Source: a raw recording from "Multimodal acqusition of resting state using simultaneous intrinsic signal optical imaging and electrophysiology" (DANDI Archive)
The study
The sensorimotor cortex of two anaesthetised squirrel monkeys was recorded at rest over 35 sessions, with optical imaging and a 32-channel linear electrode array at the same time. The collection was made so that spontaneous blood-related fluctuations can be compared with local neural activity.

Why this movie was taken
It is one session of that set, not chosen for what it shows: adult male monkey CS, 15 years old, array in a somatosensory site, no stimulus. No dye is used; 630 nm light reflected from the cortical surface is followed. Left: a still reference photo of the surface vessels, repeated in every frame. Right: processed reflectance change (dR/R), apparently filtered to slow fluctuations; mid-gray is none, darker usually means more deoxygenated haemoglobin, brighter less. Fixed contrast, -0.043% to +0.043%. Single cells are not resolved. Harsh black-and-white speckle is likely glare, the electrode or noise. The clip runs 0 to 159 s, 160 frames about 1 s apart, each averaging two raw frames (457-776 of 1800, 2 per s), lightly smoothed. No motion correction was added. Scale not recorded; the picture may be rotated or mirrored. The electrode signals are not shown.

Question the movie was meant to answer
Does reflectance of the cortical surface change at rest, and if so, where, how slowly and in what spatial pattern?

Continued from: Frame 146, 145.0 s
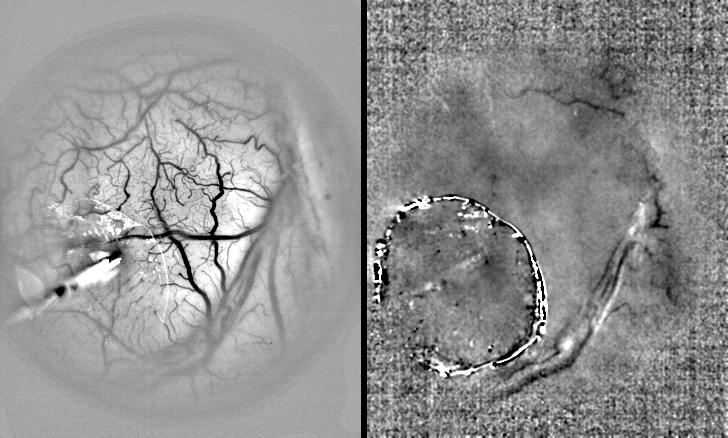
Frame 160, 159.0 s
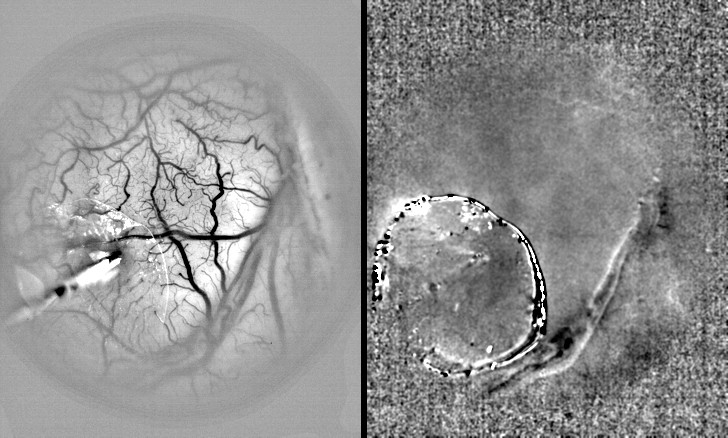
The cortex completes a sixth vessel-led dark phase at the far margin. The thin vessel and branches near the marginal vessel's end darken further to about 150 s, and a tissue patch beside the thin vessel joins them over 147-152 s. This fits arterioles filling under a shared drive before blood volume or deoxyhaemoglobin rises in the tissue. Fading is nearly simultaneous along the thin vessel over 152-157 s, with its inner part weakening no later than its marginal stretch, so clearing from the marginal end is not a fixed rule. By 159 s faint bright segments replace it, probably as the arteriole constricts.

Central tissue, bright at 152-154 s, returns towards baseline, while cortex between it and the opposite side turns mildly dark as the margin recovers, at most a weak repeat of inward recruitment. Beyond the marginal vessel, a fine branch brightens while nearby tissue stays dark. The marginal vessel's edges and end spot reverse, still ambiguous with displacement.

At rest, then, oxygenation or blood volume fluctuates over tens of seconds, often but not always from margin to centre. Slow vasomotion is one possible cause, but the filtered signal cannot fix the rhythm, and without the electrode signals the neural share stays unknown.

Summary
Cortical neurons at rest consume oxygen, arterioles set the inflow of fresh blood, and veins drain it, so surface reflectance at 630 nm follows deoxyhaemoglobin and blood volume. In this anaesthetised monkey, that balance never settled. The far margin cycled most clearly: its thin surface vessel was dark at 0 s and began darkening again near 15, 40, 68, 97 and 142 s, with brightest phases near 30, 63, 91 and 128 s. The vessel often changed before tissue along its inner course, but almost together with tissue at the outermost margin. Raised deoxyhaemoglobin or blood volume then appeared farther in, reaching central cortex at 60-65 s and again at 83-91 s; recovery followed the same order at 92-101 s. Around 118-125 s, scattered spots replaced this order without the marginal stretch of the vessel darkening, and later inward sequences were weaker. By 159 s the pattern was faint. Slow vasomotion, perhaps conducted along vessel walls, is one possible cause; swings in systemic blood pressure and a neural contribution are possible but unseen.

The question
Yes, reflectance changes at rest, and the movie answers this clearly for pattern and partly for rate. Changes are strongest at the far margin and its thin vessel (bright at 27 and 63 s, dark at 51 and 72 s), with broad domains in central cortex (dark at 63 s, bright at 75 s) and on the opposite side (bright at 20 s), and others beyond the marginal vessel. Most phases last roughly 5-15 s, and the vessel's dark phases began 15-45 s apart, three of the five intervals being 25-29 s. Neighbouring territories are often out of step; central cortex tends to follow the margin by about 13-15 s. That lag is about half a cycle, so simple alternation could look similar, and the stepwise spread is the main reason to call it inward. Filtering limits the rate: even background outside the brain varies only over about 11-80 s cycles. Six cycles are few, and fringes at the marginal vessel may reflect displacement. Neural origin cannot be judged here.

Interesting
First, the thin marginal vessel often reverses from its marginal end inward (57-63 s, 97-105 s), though not at 152-157 s. Conducted arteriolar vasomotion could do this; in anaesthetised rats slow vasomotion travels through surface arteries, but near 0.1 Hz, faster than here [PMC12715225]. A large central vein brightens and darkens almost with the thin vessel, about 2 s later, which is not what dilation followed by fresher venous blood would predict. Shared blood volume changes could explain that, or slight brain movement, since the electrode halo tends to swing oppositely. I am moderately confident of the order, less of vessel type. Two-photon measurement of diameter and flow direction would test it.

Second, dark domains appear farther inward in steps (57-63 s, 76-89 s), suggesting neighbouring arteriolar territories recruited in sequence. Confidence is moderate to low, because independent oscillators could imitate a wave and the second sequence split into two lobes. Phase maps of unfiltered data across all sessions, compared with shuffled data and electrode activity, would separate these; imaging at 570 nm, where haemoglobin absorption is nearly independent of oxygenation, would isolate blood volume.

Third, compact dark spots recur between margin and centre (about 18, 34, 66, 76 and 122 s), some lingering as surrounding tissue clears. They may mark penetrating vessels. Confidence is low, since their positions were matched by eye. Registering them to an angiogram and checking recurrence across sessions would test this.

